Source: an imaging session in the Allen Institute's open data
# Busy on grey, quiet on stripes: inhibitory cells in one patch of mouse visual cortex

A strong visual stimulus is expected to recruit inhibition, because cortical inhibitory cells usually rise along with the excitation they hold in check. In this patch of primary visual cortex they did the opposite. They were steadily active in front of an empty grey screen, and fast, high-contrast stripes turned down 94% of them, with most cells affected at every depth examined. Only 22 of 496 cells showed convincing, sustained excitation by strong stripes, and most of those faded when the stripes sped up.

The second surprise came with faint stripes. Nine cells in ten were more active for horizontal and vertical stripes than for diagonal ones. Both results suggest that these cells were largely following one shared level of network activity, which vision pushed down and movement pushed up.

## The cells and the experiment

The upper cortex contains several families of inhibitory neuron. Parvalbumin (PV) cells inhibit the bodies of excitatory cells, and somatostatin (SST) cells inhibit their dendrites. VIP cells mainly inhibit other inhibitory cells, especially SST cells, which inhibit them in return. Layer 1 holds further types. In this five-month-old male mouse, the calcium indicator jGCaMP8s was targeted to all inhibitory families at once. The session carries no labels to tell them apart, so every family name attached to a cell below is a guess.

Eight planes, each 400 µm square and from 32 to 292 µm deep, were imaged about 11 times a second for 63 minutes. They held 496 cell bodies, counting cells seen in two planes once. The mouse stood on a wheel with no task, and walked for about 8% of the time, typically at only 3 cm/s.

It saw 1,092 drifting gratings, each lasting 2 s and followed by 1 s of grey, in eight directions. In two blocks the contrast varied from 5% to 80% while the stripes drifted at one cycle per second (1 Hz, or 25 degrees per second). In two others the contrast stayed at 80% and the drift rate varied from 1 to 15 Hz. On 28 blank trials no grating came, and six minutes of grey divided the session in half.

The logged stimulus times ran 20 s early and were realigned using the cells' responses. Contrasts, rates and directions were inferred from numbered conditions, in an order that the responses support. Activity is given in points, where one point is a 1% rise in fluorescence above a cell's own low baseline (1% ΔF/F), so zero need not mean silence. Values for gratings refer to their final second, and error bars are standard errors.

## Strong gratings turn down nearly the whole population

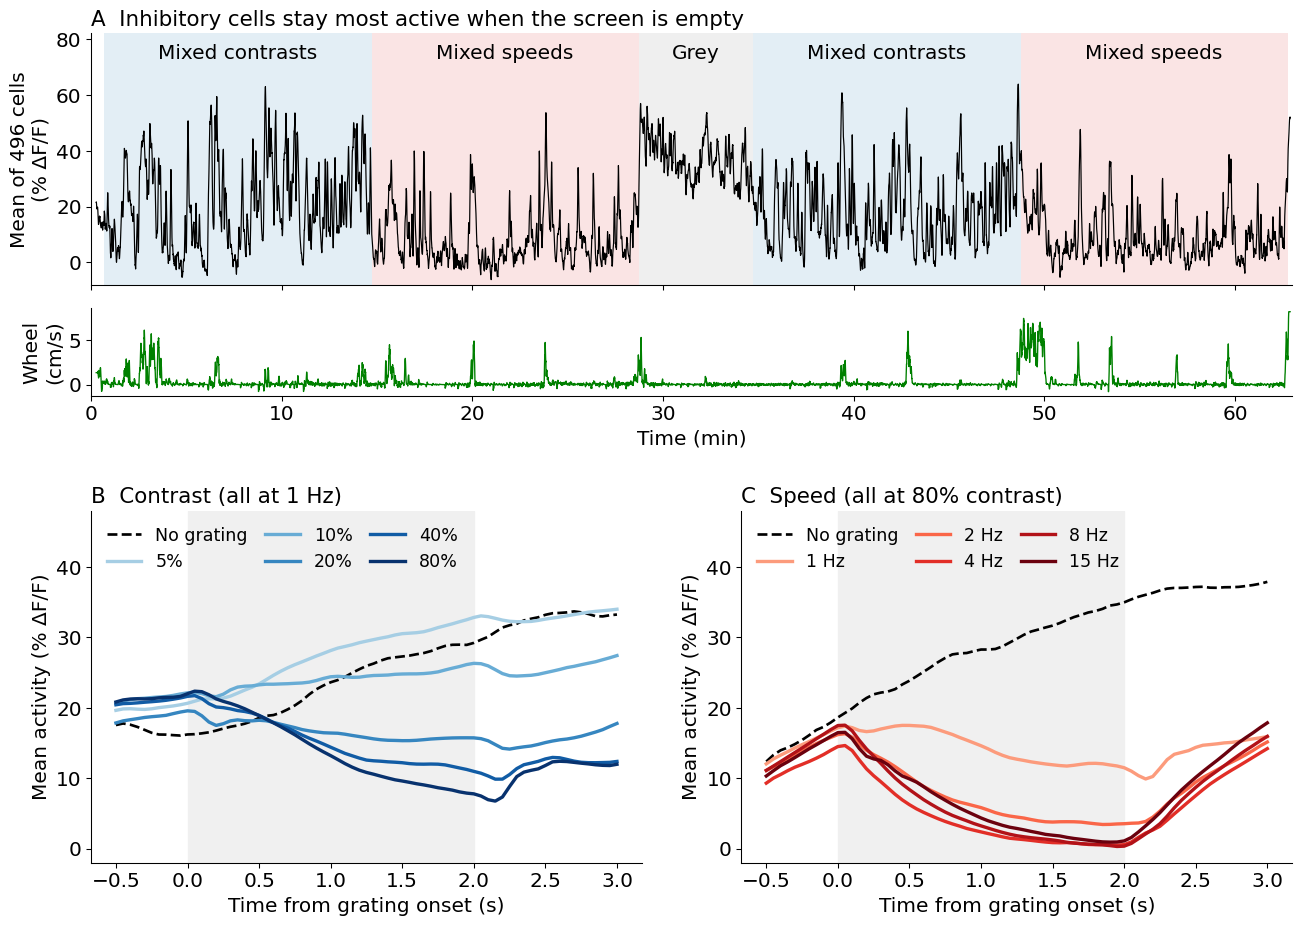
The average cell stood at 37 points during the long grey period and at 29 on blank trials. As contrast rose through 5, 10, 20, 40 and 80%, activity stepped down through 30, 25, 16, 12 and 10 points. Speed removed what was left. At full contrast, activity was 12 points at 1 Hz, 4 at 2 Hz, and only 1 to 2 from 4 to 15 Hz.

These fast gratings, from 4 to 15 Hz, significantly lowered 464 of the 496 cells relative to the preceding grey. Slow, strong gratings lowered 382. The population fell on 326 of 330 fast trials, and the fall was half complete in 0.5 s, a figure that includes the slow decay of the calcium signal. The share suppressed by fast gratings was 84–100% in every plane and at least 90% in every quarter of the field.

The cells were not simply coming down from a burst at the end of the previous grating, because they stayed high for as long as the grey lasted. When a grating was skipped in the speed blocks, they climbed smoothly from 3 points to 19 after one second and 35 after three. Over the long grey period they eased only from 44 points in the first minute to 31 in the sixth.

Nor did movement or background light explain the fall. It appeared in 470 cells on trials when the wheel was essentially motionless. The surrounding mesh of inhibitory axons and dendrites, the neuropil, dimmed too, but 430 cells still fell after its signal was subtracted in full.

Other work makes part of this familiar. VIP cells are suppressed by high-contrast gratings (Millman et al., 2020, eLife), and so is the small Sncg family. But in a survey of molecularly identified cells, responsive PV and SST cells were almost always excited, and most families were excited on balance (Bugeon et al., 2022, Nature). That survey used briefer, finer gratings centred on the cells' receptive fields, but Millman and colleagues found SST cells excited by slow gratings as coarse as these. The suppression here is too widespread to assign comfortably to one or two families.

The probable mechanism is a loss of shared excitation. Inhibitory cells draw much of their drive from their excitatory neighbours. In mouse cortex this loop is strong enough that stimulating the inhibitory cells can end up lowering their own firing (Sanzeni et al., 2020, eLife). Excitatory cells were not recorded here, so that remains an interpretation.

## Faint diagonal stripes suppress more than horizontal or vertical ones

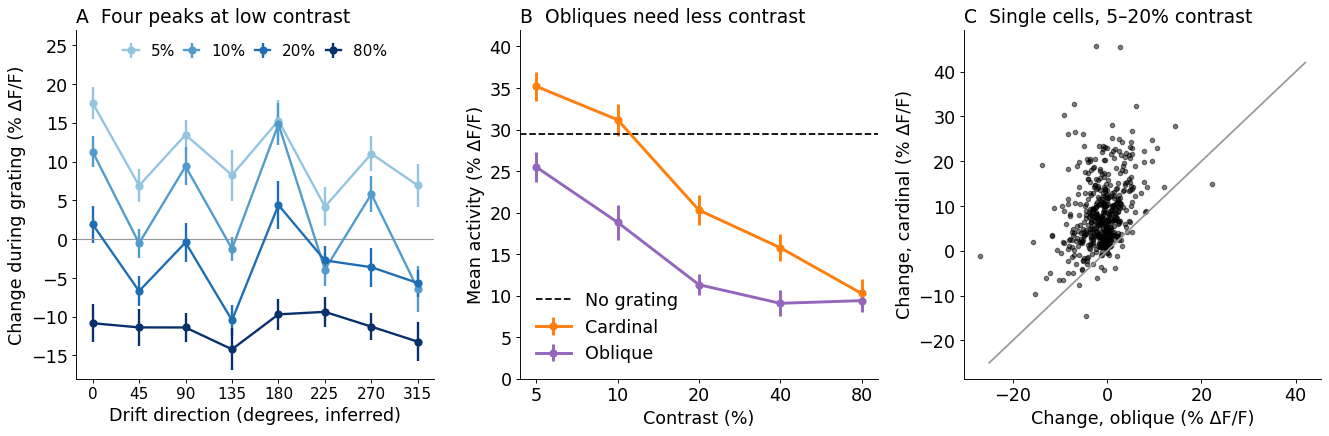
At low contrast, the population's response zigzagged around the compass. Going by the inferred angles, it peaked at the four cardinal directions, meaning horizontal and vertical motion, and dipped at the four oblique directions between them. At 10% contrast, cardinal gratings left the cells at 31 points, much like a blank screen, while obliques brought them down to 19. Cardinal gratings needed twice the contrast to do the same.

Across contrasts of 5–20% the gap averaged 9.6 points, more than twice the largest gap in 10,000 shuffles of the trial labels. Cardinals were significantly favoured by 454 cells and obliques by just two, and three-quarters of cells still favoured cardinals with the neuropil subtracted in full. The gap opened about 0.4 s after the grating appeared and was present in all eight planes. It measured 8.9 points in the first half of the session, 10.4 in the second, and 10.7 when the wheel was motionless. For 1 Hz gratings at 80% contrast it shrank to 1–3 points and was no longer significant, although a reliable gap of 3–4 points remained at 2–4 Hz.

Faint cardinal gratings may even excite the population. At 5% contrast they exceeded blank trials from the same blocks by 5 ± 3 points, which is too uncertain to settle the matter.

Mouse visual cortex is known to over-represent cardinal orientations, and mice discriminate them better early in training (Wiesbrock et al., 2022, Frontiers in Cellular Neuroscience). A likely account is that each inhibitory cell pools many excitatory inputs. Their individual preferences cancel, and the bias they have in common survives. Cardinal gratings would then supply enough excitation to offset a broadly tuned suppression, until high contrast lets suppression dominate. Eye movements that follow some directions better than others could also contribute, and no eye record was available.

One published result did not appear. Identified VIP cells strongly prefer faint front-to-back motion, especially during running (Millman et al., 2020). In this mixed population and mostly stationary mouse, horizontal motion beat vertical by 5 points, but the two horizontal directions were indistinguishable.

## A small minority is driven, but is unlikely to cause the deepest suppression

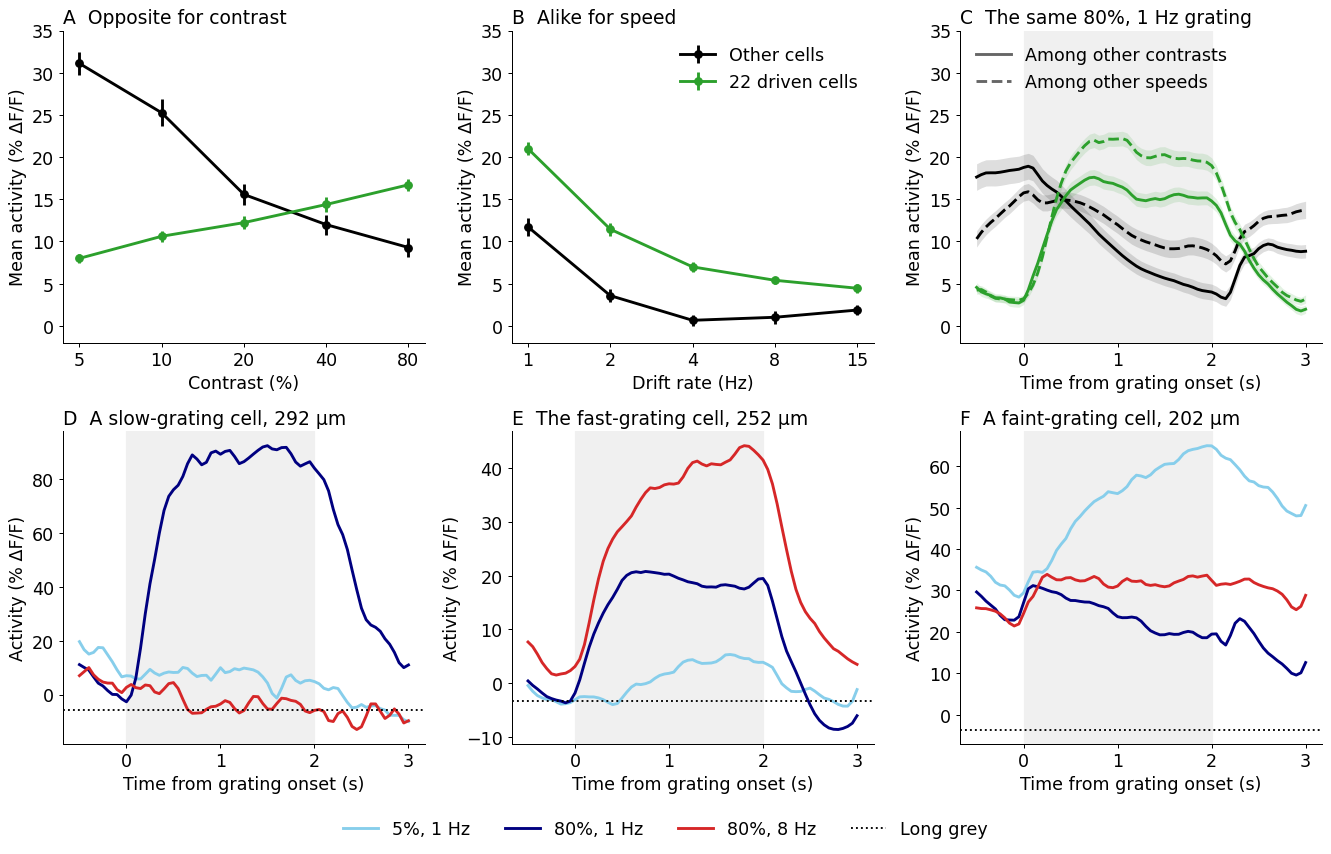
Twenty-two cells, 4% of the total, stayed excited by slow, strong gratings whether or not background light was subtracted, and exceeded their level on blank trials. About 40 met the same standard in the grating's first second, and a looser count of sustained responses gives 49. The 22 were nearly quiet on the long grey screen, at 4 points, and climbed from 8 to 17 points as contrast rose from 5% to 80%. Fourteen lay deeper than 200 µm, making up 7% of the cells there against 3% above. Twenty distinguished between the directions of slow, strong gratings, as did only 30% of the whole population.

Their liking for high contrast resembles that of SST cells. It is tempting to conclude that they inhibit everyone else, and the mirror-image contrast curves fit that idea.

Two observations go against it. First, the driven cells faded with speed, from 21 points at 1 Hz to 7 at 4 Hz and under 5 at 15 Hz. Eighteen of the 22 preferred the slowest rate, and cells picked from the first half of the session showed the same decline in the second. They were therefore weak just when the majority was most suppressed. Second, if they caused the extra suppression by faint obliques, they should have favoured obliques. Instead 19 leaned towards cardinals, or 12 with the neuropil subtracted in full, and at most two clearly preferred obliques.

Whatever quiets this patch during fast motion therefore seems to lie largely outside the imaged cells. Deeper inhibitory neurons are one candidate, and a fall in input from the thalamus is another. A grey screen is known to sustain a 60 Hz rhythm of thalamic origin that contrast suppresses (Saleem et al., 2017, Neuron), so an empty screen need not mean an idle input.

## Three cells that stand apart

The lower row of the figure shows how selective the exceptions could be. One cell at 292 µm reached about 90 points for slow, strong gratings. It gave nothing at 8 Hz, although the stripes had the same spacing and contrast.

A cell at 252 µm was the only one with a large, unambiguous response to fast gratings. It peaked at 8 Hz, at about 40 points, while the neuropil around it dimmed. Its response more than halved between the two halves of the session, but its preference held. Fifteen other cells seemed to rise with fast gratings, yet only one of them did so before background subtraction. Most could be artefacts of removing a dimming background.

A third cell, at 202 µm, was quiet through the long grey period but reached about 60 points with 5% gratings, against about 20 with slow 80% gratings. It fell quiet within seconds of the last grating before the grey. It seemed to need a pattern on the screen, yet preferred the faintest one, as identified VIP cells do. These cells show that visual excitation did reach the patch, even for stimuli that suppressed most of their neighbours.

## Recent gratings matter, but the hour does not

The majority carried a trace of earlier contrasts. The previous grating influenced their activity 53% as much as the one on the screen, the grating before that 25% as much, and the one before that 15%. A 5% grating left the population at 41 points when it followed another 5% grating, but at 23 when it followed an 80% one. The driven cells showed no such carry-over.

Some of this memory is probably calcium lingering in cell bodies, since it was only half as strong in the neuropil. But the previous grating still weighed about 30% after allowing for the decay seen during fast gratings. Suppression also outlasted slow stripes. Within the speed blocks, the majority regained 15 points in the second of grey after a fast grating. After a slow one they regained only 4, and stalled far below their grey-screen level. Slow stripes may therefore leave the network adapted, although calcium and firing cannot be fully separated here.

The same 80%, 1 Hz grating occurred in both kinds of block, and its effect depended on the setting (panel C above). With the mouse stationary, it lowered the majority by 12 points among other contrasts but by only 3.5 among other speeds, partly because they started lower. Nearly nine cells in ten were significantly suppressed in the first setting, and about half in the second. The driven cells shifted the same way, rising by 12 and 17 points. However, five of them supplied almost all of that difference, and it was not significant with the neuropil subtracted in full.

Over the hour, the suppression itself did not habituate. Fast gratings lowered activity by 11 to 12.5 points in every third of both speed blocks. The pattern of stronger and weaker suppression across cells was also stable, correlating at 0.84 between halves.

## Walking lifts the population without blocking suppression

Walking raised 350 cells (71%) and lowered 21, with an average gain of 16 points once the stimulus was allowed for. This matches the well-known recruitment of cortical inhibitory cells by locomotion and arousal, which is thought to involve acetylcholine.

Vision and walking roughly added together. Fast gratings lowered activity by 13 points on the 29 walking trials and by 12 on stationary ones. The cells ended at 16 points when the mouse walked and near zero when it stood. Even so, a mouse standing before a grey screen had more than twice the inhibitory calcium signal, 36 points, of the same mouse walking before fast stripes. In this slow-moving animal, the screen counted for more than locomotion.

## Small twitches reveal differences between depths

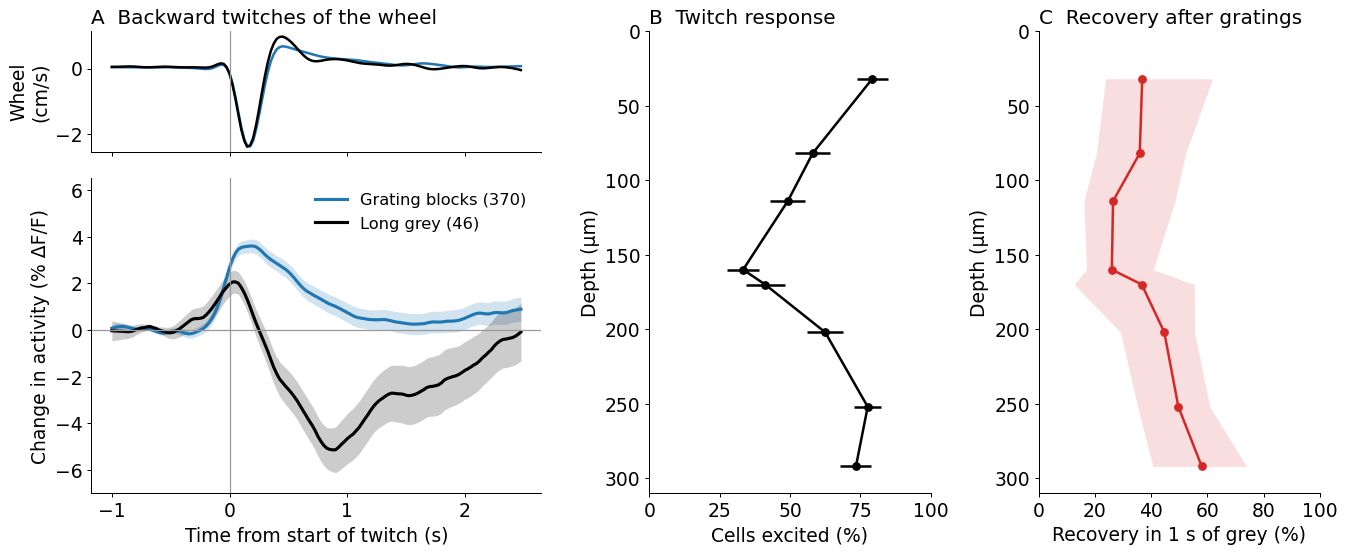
Between walks, the mouse made 416 isolated twitches, nearly all of which pulled the wheel back by about half a centimetre. These raised 295 cells and lowered 53, giving a population peak of about 3 points. The rise led the wheel by roughly 0.1 s. That is only one imaging frame, and muscles tense before a wheel turns, so it does not show that the cells predict the act.

Unlike grating suppression, the twitch response depended strongly on depth. It excited 79% of cells at 32 µm, in layer 1, only 37% at 160–170 µm, and 76% at 252–292 µm. The middle depths were also the slowest to recover from fast gratings, which could reflect calcium handling as well as firing. In one second of grey, the median cell at 114–160 µm regained 26% of the distance to its grey-screen level, against 52% at 252–292 µm. Both depth patterns survived full subtraction of the neuropil.

The mix of families probably changes along this path. Layer 1 cells sit among long-range inputs that could report movement, VIP cells are concentrated in upper layer 2/3, and PV cells become more common below.

The aftermath of a twitch depended on the setting. During the long grey period, the brief rise gave way to a dip of 4.3 ± 1.0 points about a second later. During grating blocks, the same wheel movement left activity 1 point higher. A twitch may briefly interrupt whatever sustains the grey-screen state. Brain movement could contribute to the early rise, but it would not easily produce a late dip in only one setting. There was only one long grey period, however, with 46 twitches.

## What this patch does and does not show

In this one mouse, the upper-layer inhibitory population was active by default. Contrast and speed lowered it, cardinal orientations partly spared it, and movement raised it. Because so many cells, presumably of several families, moved together, the likeliest explanation is a change in the drive they share.

The largest unknown is where the patch was looking. Its receptive fields were not mapped in this session. If they lay near or beyond the edge of the stimulus, the gratings would have acted mainly on their suppressive surround, which could explain why so few cells were excited. The strongly driven cells and the uniformity across the field weigh somewhat against this, but do not exclude it. The 94% therefore describes this site with these coarse gratings, and should not be taken as a figure for visual cortex in general.

